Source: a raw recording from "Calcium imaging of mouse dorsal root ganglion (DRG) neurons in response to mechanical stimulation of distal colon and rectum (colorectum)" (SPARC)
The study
The authors keep mouse DRGs (T12 to S1) connected to the distal colon and rectum ex vivo, in Krebs solution at 32–34°C, and image sensory neurons while the colorectum is stimulated mechanically (distension, mucosal shear) and then chemically. The aim is to characterise colorectal afferents and map where they lie across ganglia.

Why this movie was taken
It is one of many recordings across ganglia, mice and stimuli, and was not selected for its content. It shows the T12 ganglion of a 17.5-week female, zymosan group (not explained in the record). VGLUT2 sensory neurons express GCaMP6f (brighter when calcium rises); only a small share of a ganglion's neurons serve the colon. The stimulus, inferred from the file name, is probably graded colorectal distension (15 to 60 mmHg steps); onset times are not recorded. Widefield. Top: fluorescence as deposited, reduced in size. Bottom: same field, aligned, showing local rise over baseline relative to surroundings (black none, white 4%), lightly smoothed; field-wide changes are hidden, and focus shifts, movement, debris or dust can light it up. 175 frames, 0 to 34.8 s, one kept in 12, so brief events can be missed. Scale unknown; the record's frame rate does not fit this file.

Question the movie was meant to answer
Does fluorescence change in any individual spots of the ganglion during the recording, and if so where, when and for how long?

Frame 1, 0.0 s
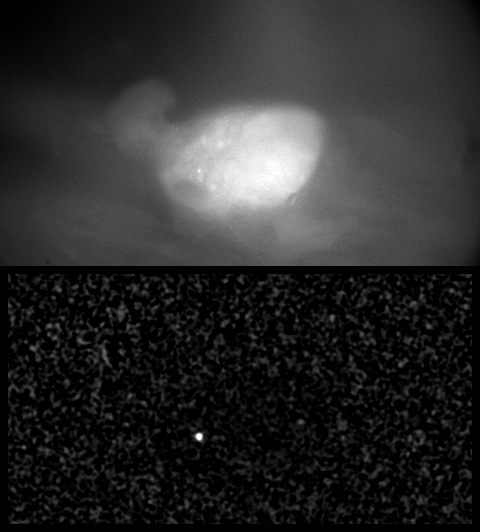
The T12 ganglion is a capsule packed with sensory cell bodies, each sending one axon branch to the periphery and one to the spinal cord. In colorectal afferents, stretch of the gut wall opens mechanically gated channels at the endings and triggers spikes that travel to the ganglion. When spikes invade the soma, voltage-gated calcium channels open and GCaMP6f brightens; the signal then decays over hundreds of milliseconds or longer as calcium is cleared, so it reports firing with a lag. The experiment, probably graded distension, asks which of these few cells respond.

Most of the ganglion is at rest: its strong glow is summed resting GCaMP fluorescence from many overlapping, out-of-focus VGLUT2 neurons, with only a few somata distinct toward the end bearing the dimmer lobe, perhaps root or nerve tissue. One compact spot there already exceeds its baseline strongly, and it coincides with a cluster of bright somata, so a single neuron probably has raised calcium as recording begins. A much weaker spot toward the opposite end barely clears the noise. Without a stimulus time, the active cell could be firing spontaneously or already driven; a focus shift on a bright cell remains possible, and its decay will help decide.

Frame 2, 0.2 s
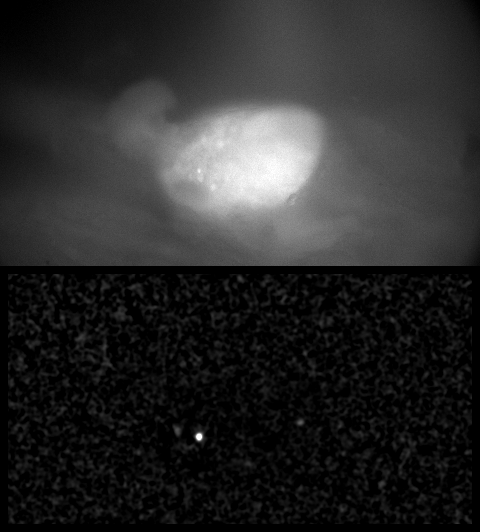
The same neuron near the lobed end still holds raised calcium. Its spot stays compact, in the same place and at the top of the display range, so a further rise or the start of decay would be hidden. A fifth of a second is short relative to calcium clearance from a soma, so the persistence fits either continued firing or the slow tail of an earlier burst, and does not yet rule out a focus offset.

The weak spot toward the opposite end has stayed in place and now stands out better from a quieter background, which makes it less likely to be noise; it is probably a second, dimmer or deeper cell with modestly raised calcium.

A faint wedge has also appeared between the bright neuron and the ganglion's nearby margin. It could be a neighbouring soma starting to respond, but its irregular shape close to an edge fits slight tissue movement equally well, so it needs to persist before it counts as a response.

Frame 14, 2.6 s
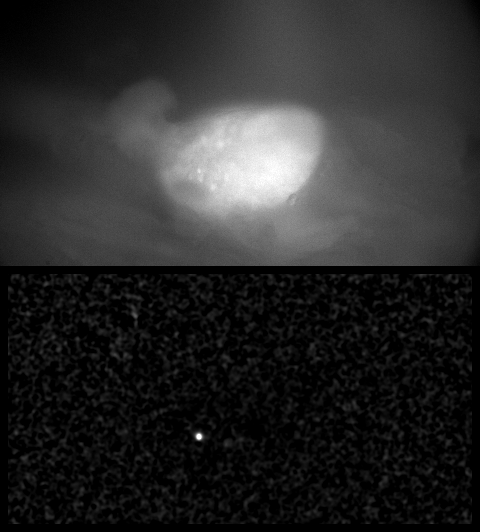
The neuron near the lobed end is keeping its calcium high: its spot remains compact and saturated throughout these 2.4 s. The soma's own fluorescence, which is not clipped, slips by about 2% relative to its surroundings by 1.6 s and then levels off. A GCaMP6f signal from one brief burst would usually have fallen much further by now; in mouse DRG somata it usually returns to baseline within 1–2 s of a spike [PMC6513768]. Sustained firing, or slow clearance after a long burst, is more likely, though a fixed focus offset still fits.

The wedge beside it behaves differently. It had faded by 0.6 s, came back brighter and rounder in the same place at 1.4 s, weakened by 1.8 s and was gone by 2.2 s. That return and sub-second fade fit a neighbouring neuron firing intermittently, but repeated movement of the nearby margin could do the same.

The weak spot toward the opposite end has faded into the noise over about a second or more, as expected if calcium was being cleared. A new faint patch on the inner side of the bright neuron is not yet a response, and the streak beyond the ganglion is probably not neuronal.

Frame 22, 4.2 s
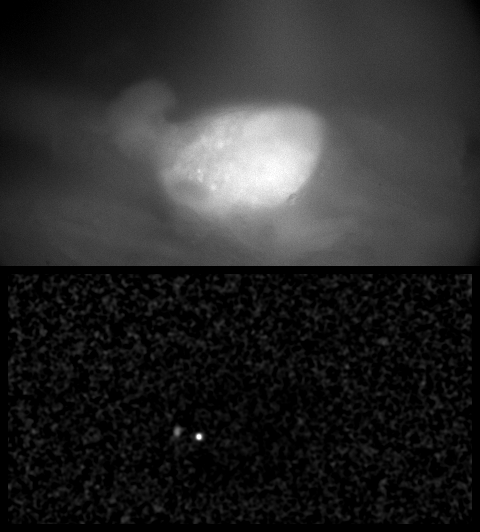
The neuron-like source between the bright cell and the ganglion's nearby margin has turned on for a third time, and this time it holds. It is absent at 2.8 s, just visible at 3.2 s, brighter by 3.6 s, and still near that level at 4.2 s, so this episode has lasted at least a second. GCaMP6f usually rises within about a tenth of a second of a brief burst. A climb over some 0.4 s followed by a plateau is therefore more like calcium building up during repeated spikes. The repeated return to one place, while other ganglion edges stay quiet, favours a second active neuron, but its slightly elongated shape beside the margin still allows for local movement.

The bright neuron remains saturated after 4.2 s, which makes one early burst still less likely, though a fixed focus offset remains possible. The faint patch on its inner side faded, so it does not count as a response.

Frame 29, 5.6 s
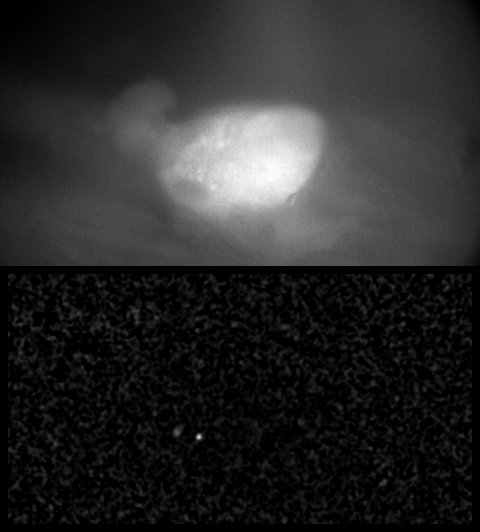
The bright neuron is finally losing its signal, which fits calcium being pumped and buffered away faster than spikes bring it in. Its spot starts to shrink from about 4.4 s and dims through 5.2 and 5.6 s without moving, although it remains well above baseline. A decline this slow suggests firing that is tapering off or slow clearance after a long train. It also weakens the idea of a fixed focus offset, and the other distinct somata keep the same brightness and sharpness meanwhile, so a focus drift does not explain the fall.

The source beside it fades by 4.6 s, stays absent through 5.2 s, and returns from 5.4 s. Rises roughly one to two seconds apart could be intermittent bursting. The latest patch is dimmer, elongated and tilted, but it is centred where the earlier ones were and the ganglion's edges stay still while it brightens, so an intermittently active neuron is a better explanation than movement of the margin.

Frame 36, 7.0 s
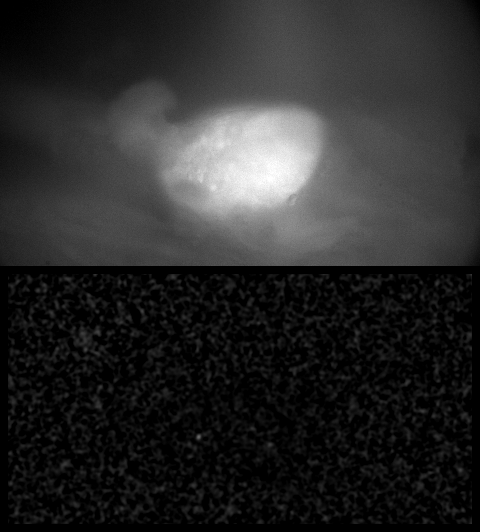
The bright neuron near the lobed end is still returning toward rest. Its spot dims from 5.6 to about 6.6 s without moving, then lingers as a small, weak signal through 7.0 s. Fading over more than two seconds, with no clear new rise, suggests that spiking has stopped or become sparse while pumps and buffers clear a large calcium load, although a low rate of continued firing could slow the tail. The surrounding somata stay as distinct as before, which again argues that the fall is a calcium change.

The source beside it stays up until about 6.2 s, is nearly gone by 6.6 s and is absent afterwards. This latest episode lasted about a second, much briefer than the bright neuron's decline, so the two are not simply rising and falling together. Intermittent firing of a separate neuron explains this best, since the ganglion's edges do not brighten with it.

A faint spot deep in the ganglion at 7.0 s needs to persist before it counts as a response.

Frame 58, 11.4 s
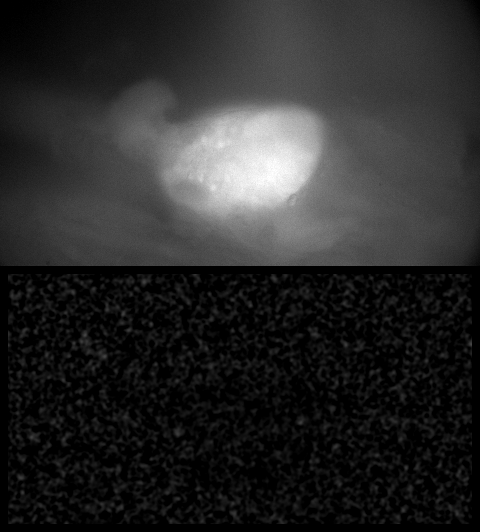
The bright neuron near the lobed end has completed its return to rest: its spot is barely visible at 7.8 s, is lost in noise by 8.4 s, and does not come back in this interval. The whole fall took roughly four seconds, with a time constant of about two, and ended at baseline. GCaMP6f in mouse DRG somata usually recovers from a spike within 1–2 s [PMC6513768], so firing probably tapered off, or a large load was cleared slowly. The return to baseline argues further against a fixed focus offset.

The weak cell toward the opposite end, raised when recording began, now responds again. It is faint around 8.6–8.8 s, then forms a compact spot in the same place at 10.0 and 10.6 s, and is fading by 11.4 s. That rise and decay over about two seconds fit a short spike burst in a dim or deep neuron, and its return to one place makes noise unlikely. It could be a separate afferent with a different threshold, but without stimulus timing that is a guess.

The intermittent source between the formerly bright neuron and its margin flickers weakly near 9.6 s and again from 11.2 s. The deep spot seen at 7.0 s faded within about a second.

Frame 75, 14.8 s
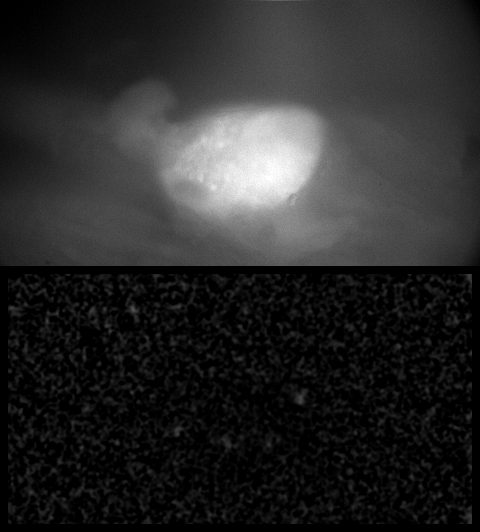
Most of the ganglion stays near rest, and the neuron near the lobed end shows no second rise, so whatever drove its long calcium load has probably not resumed.

The small source between that neuron and the margin does return. It is faint at 11.4 s, lost by 12.0 s, back at 12.6 s, lost at 13.0 s, back at 13.6 s, lost at 14.2 s and back at 14.8 s, always in the same place. Short bursts with clearance between them could produce this. Its almost regular rhythm of about a second might suggest pulsing movement, but the ganglion's edges do not brighten in step with it, so slow rhythmic bursting of one neuron is more likely.

A spot deep in the ganglion, inward of one long margin, appears at 12.2 s and fades by about 12.8 s. It clears the noise and keeps a soma-like size, so it may be a brief burst in a dim cell.

The cell at the opposite end stays quiet after about 12 s. At 14.8 s a brighter patch appears near it but clearly offset, so it may be another neuron beginning to fire. Two weaker patches lie deeper in the ganglion, but a similar spot outside it shows that noise alone reaches this level, so they need to persist.

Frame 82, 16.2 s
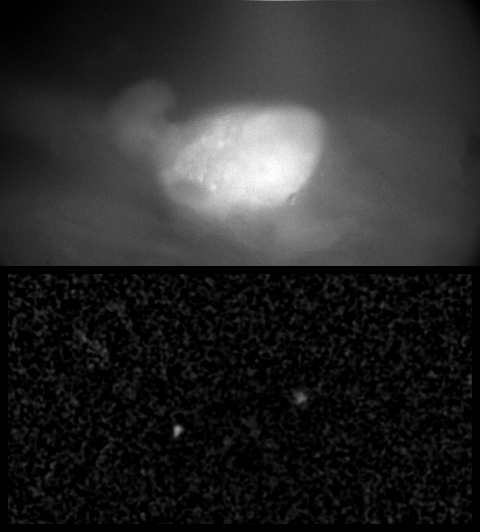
Two separate cells now appear to be loading calcium together. The intermittent source near the lobed-end margin stays up after 14.8 s instead of dropping out: it is weak until 15.2 s, clearly brighter at 15.6 s and climbing to 16.2 s, when it forms a compact spot about 3% above its surroundings. Stepwise growth over more than a second suggests repeated spikes adding calcium faster than it is cleared. It also breaks the roughly one-second rhythm, as a neuron shifting from brief bursts to sustained firing would.

The offset patch toward the opposite end has also lasted 1.4 s in place and strengthened slightly, so it passes the persistence test. Its broader, softer outline probably reflects a deeper soma blurred by overlying tissue. A shared drive, such as a distension step, could recruit both cells, but that is a guess without stimulus timing.

Of the two weaker deep patches, one disappears early and the other stays faintly up, close to noise.

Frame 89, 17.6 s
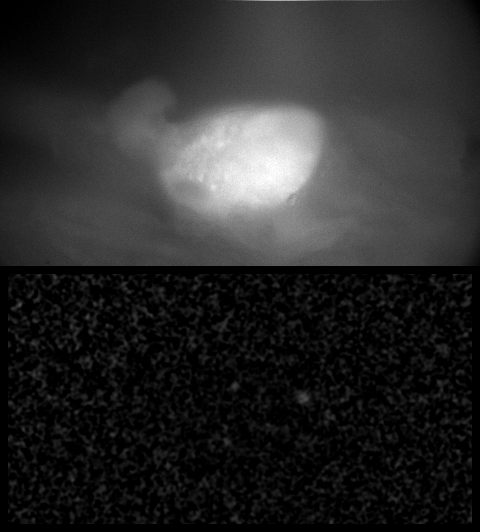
The two cells that rose together now part ways. The source at the lobed-end margin stays up until 16.8 s, is much weaker by 17.2 s and is nearly lost by 17.4 s, ending an episode of about 2.5 s. Its fall takes roughly half a second, against about four seconds for the bright neuron, so it probably stopped firing abruptly with a smaller calcium load to clear. Tissue slipping back into position would have marked the ganglion's edges as well, and they stay quiet.

The cell toward the opposite end outlasts it. Its soft spot stays in place through 17.6 s, now nearly 3 s old and somewhat dimmer, which suggests firing is tapering while calcium is cleared. The separate endings weaken the shared-drive idea, although afferents can adapt to one stimulus at different rates.

One of the weak deep patches is still faintly detectable, and another faint spot appears just inside one long margin at 17.6 s; both remain close to noise.

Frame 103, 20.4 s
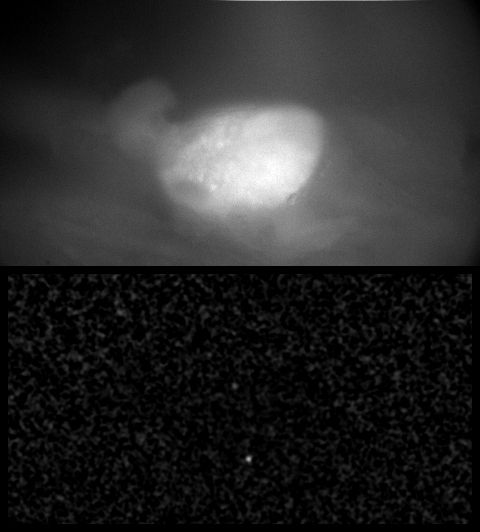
Activity is staggered across a few cells, not shared by the ganglion as a block. The soft-edged cell toward the end away from the lobe finishes its response: it persists at 18.0 s, is barely visible at 18.6 s and is lost by about 19 s, about four seconds after it appeared, consistent with firing stopping and calcium being cleared.

Meanwhile a faint spot just inside one long margin, about midway along it, earns recognition as a probable neuron. It brightens by 18.6 s, stays in place through 20.0 s and weakens at 20.4 s, so repeated spikes probably held its calcium up for more than two seconds. The weak patch deeper in the ganglion flickers in place until about 19.6 s and then disappears, so it may be a dim, intermittent cell.

Near the opposite long margin, a very compact spot appears at about 19.8 s and is much brighter by 20.4 s. A superficial soma starting to fire fits, but drifting debris could look similar until its decay is seen. Staggered timing could reflect different thresholds or spontaneous firing.

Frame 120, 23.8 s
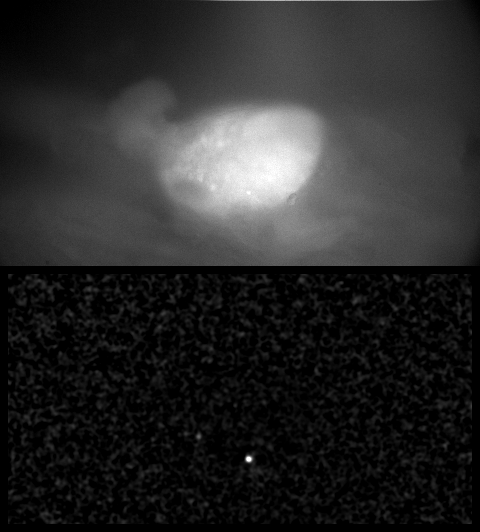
One neuron near the long margin now dominates the ganglion's activity, loading far more calcium than the weaker cells just before it. Its signal climbs from 20.4 s to the display ceiling by 21.0 s and holds there through 23.8 s. It also emerges as a distinct bright soma in the fluorescence itself, about 5–6% above its surroundings' baseline. Rising over about a second and then staying high for nearly three suggests a sustained spike train that keeps calcium entry at or above clearance. Its fixed position and soma-like size make drifting debris, which I raised earlier, less likely.

The probable neuron by the opposite long margin falls into noise by about 21.0 s. The intermittent source at the lobed-end margin gives one more brief rise at 22.2–22.6 s.

The first bright neuron, among the distinct somata toward the lobed end, now starts a second, weaker rise: a spot appears exactly in its place at 23.2 s and strengthens by 23.8 s. A spot deep in the ganglion, where one flickered at 12.2 s, returns at about the same moment and is fading by 23.8 s. Both could be short bursts. Most other cells stay quiet, which fits sparse recruitment or spontaneous firing.

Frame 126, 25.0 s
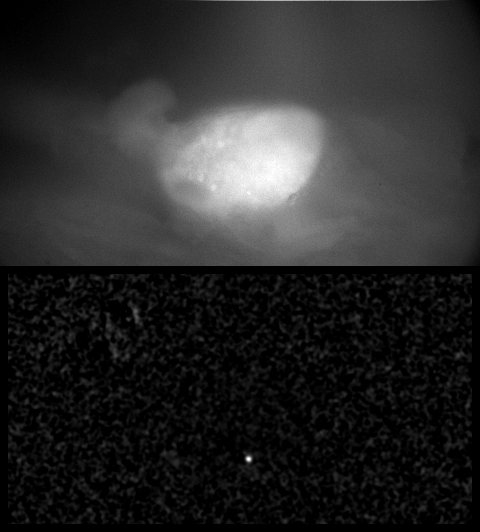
The dominant neuron near the long margin is probably passing its peak, with calcium clearance starting to outpace entry as its firing slows. Its spot stays fixed and its centre is still near the display ceiling, but its bright core has shrunk by 25.0 s and the soma stands out less from the surrounding glow. The somata toward the lobed end remain as distinct as before, so general defocus is a poor explanation. Calcium has now been high for about four seconds, a duration that fits a sustained spike train.

The first bright neuron's second rise is short: its spot is much weaker by 24.0 s and near noise from 24.2 s, with a slight excess lingering in its fluorescence. Having lasted about a second at a quarter of its opening level, this was probably a brief burst.

Streaks appear from 24.8 s beside and beyond the dimmer lobe; their elongated shape and position largely outside the ganglion suggest slight tissue or bath movement, not neuronal firing. A diffuse patch near the lobed-end margin at 25.0 s barely exceeds noise.

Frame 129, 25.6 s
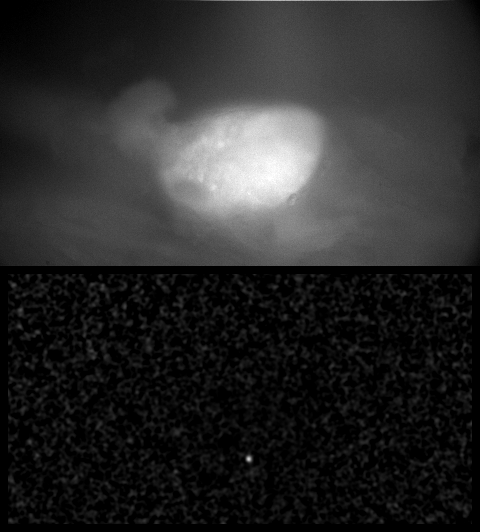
The dominant neuron near the long margin is now clearly clearing calcium. Its spot stays fixed but keeps shrinking, and by 25.6 s its centre has dropped below the display ceiling, while the soma fades further into the surrounding glow. This supports the earlier reading that its peak has passed: firing has probably slowed or stopped, so pumps and buffers remove calcium faster than it enters. The decline is gradual, and the signal remains well above baseline, so occasional spikes may still be slowing it. The lobed-end somata stay distinct, which again argues against a general loss of focus.

The intermittent source by the lobed-end margin flickers at 25.4 s in its usual place and is weaker by 25.6 s, so it has probably fired only briefly. The diffuse patch near that margin at 25.0 s disappears, and the streaks around the dimmer lobe largely vanish by 25.4 s, as expected for a passing movement.

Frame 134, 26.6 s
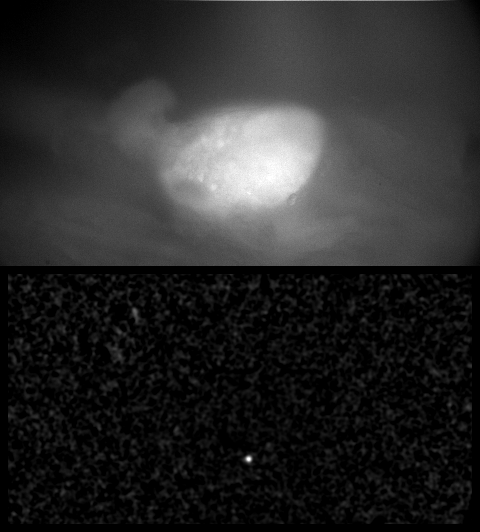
The dominant neuron near the long margin has probably resumed firing before finishing its recovery. Its calcium keeps falling until about 26.0 s, stays low at 26.2 s, then climbs in the same place at 26.4 and 26.6 s, when its spot is brighter and larger than at 25.6 s and its centre is back near the display ceiling. Clearance alone cannot reverse a decline, so a fresh burst probably brought calcium in on top of what remained. The firing I suggested had slowed or stopped was therefore more likely pausing.

The ganglion shifts very slightly as this rise begins, and streaks return around the dimmer lobe at 26.6 s, so a focus change could brighten the cell too. However, the shift is far too small to account for it sideways, and the other distinct somata do not brighten, which favours renewed spiking in this one soma. The intermittent source and a patch deeper in the ganglion barely exceed noise, so no other cell clearly joins in.

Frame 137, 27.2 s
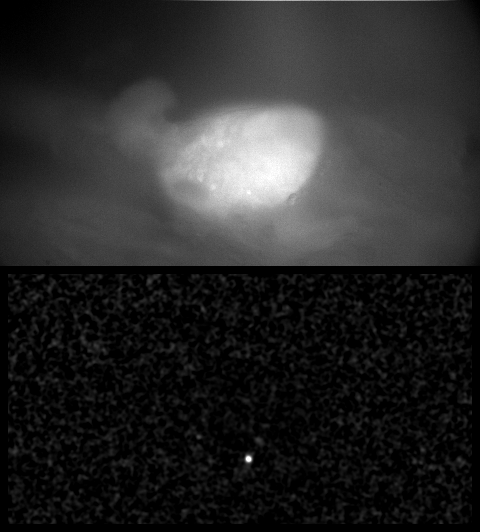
The dominant neuron near the long margin has gone on firing after its restart. Its spot stays fixed while its bright core grows from 26.6 to 27.2 s and reaches the display ceiling, and its soma stands out again from the surrounding glow. Holding calcium high for over half a second after the rebound suggests repeated spikes, not one brief burst. The streaks around the dimmer lobe weaken at 26.8 s and are gone by 27.0 s without the cell dimming, and the other distinct somata do not brighten with it, which makes movement or focus a poorer explanation.

Two weak spots appear at about 27.0 s and remain at 27.2 s, and both lie where cells were active before: one deep in the ganglion, just inward of the dominant neuron, where spots rose at 12.2 and 23.2 s, and one at the first bright neuron. Their return to known places makes noise unlikely. They rose together at about 23.2 s as well, so a shared drive is possible, but two coincidences are too few to show it.

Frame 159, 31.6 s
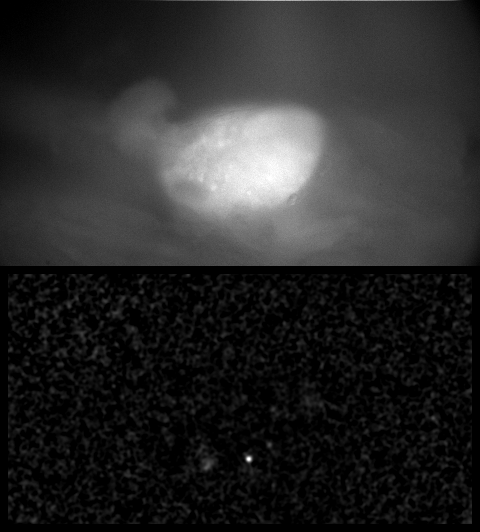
The dominant neuron near the long margin clears calcium and then reloads within this interval. Its spot is large and bright through about 28.6 s, clearly smaller by 29.4 s and lowest at about 30.4 s, though well above baseline; it then jumps back to the display ceiling at 31.0 s and has partly fallen by 31.6 s. Clearance alone cannot produce that jump, so a short new burst probably added calcium to what remained.

The first bright neuron rises again, weakly. Its spot recurs in place from 28.6 to 30.8 s, strongest near 29.8 s, and is almost lost by 31.6 s. Repeated weak bursts in a cell that was strongly active at the start fit this; slight tissue shifts at this time could add to it.

A separate source develops near the lobed-end part of the long margin, at the edge of a dark oval: seen at 28.0 s, almost lost at 28.6 s, then held from 29.4 to 31.6 s. It lies well away from the earlier intermittent source, which stays quiet. Its broad, uneven outline suggests a blurred, deeper cell or local tissue movement. The spot just inward of the dominant neuron faded by about 28.0 s; the faint one there now is offset and unconfirmed.

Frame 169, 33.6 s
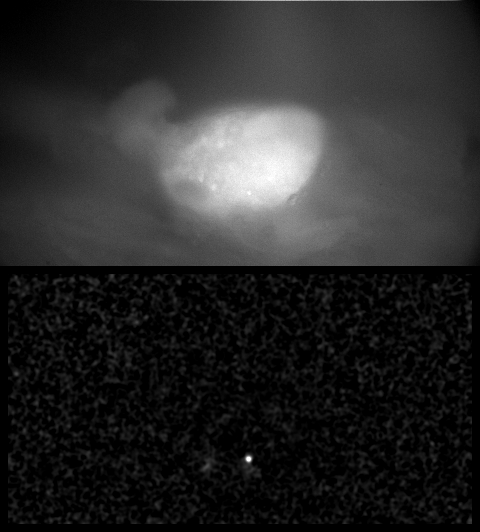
The dominant neuron near the long margin is reloading calcium, so its firing has probably picked up again. Its spot stays fixed, grows steadily from 31.6 s to a peak at about 32.8–33.0 s, and is already slightly smaller by 33.6 s, while its soma stands out sharply from the glow. Another reversal before full recovery fits firing that waxes and wanes, with each new train adding to calcium not yet cleared. A faint haze beside the soma, toward the margin, could be its own blurred light or slight movement, so a small focus contribution remains possible.

The broad source near the lobed-end part of the long margin persists through 33.2 s and weakens by 33.6 s, but its outline spreads along the margin around 32.2 to 32.6 s, then becomes a tilted streak. A single soma should keep its shape, so local movement may explain part of this signal. The earlier intermittent source flickers once in its own place at about 32.0 s.

The faint spot inward of the dominant neuron fades into noise, leaving no evidence of wider recruitment.

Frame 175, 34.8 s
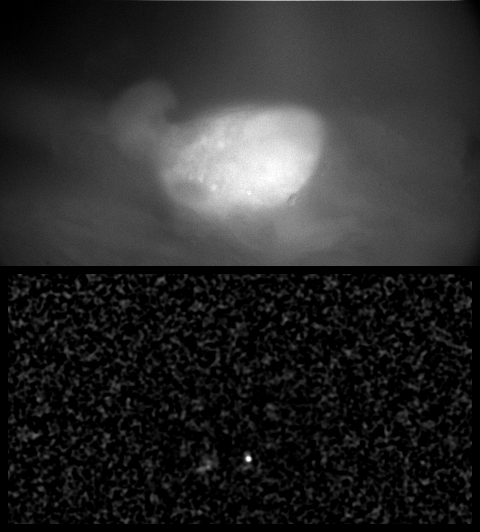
The dominant neuron near the long margin ends the recording with calcium still high, about 15 s after its first rise. Its spot stays fixed with its centre near the display ceiling. It shrinks until about 34.2 s and then holds or recovers slightly by 34.8 s, so clearance had begun to gain after the latest reload but firing has probably not stopped. No return to baseline is seen, so the full length of this response stays unknown.

The broad source near the lobed-end part of the long margin does not go on fading: it persists and strengthens slightly from about 34.2 s. Its uneven, changing outline remains a poor match for one sharp soma, so a deep neuron blurred by tissue movement, or movement alone, could explain it. Faint haze beyond the ganglion at 34.4 to 34.6 s disappears, and the coarser background at 34.8 s is noise.

Overall, two cells carried large, prolonged calcium loads at different times while most stayed quiet. That fits sparse recruitment, but without stimulus timing neither can be called a colorectal afferent.

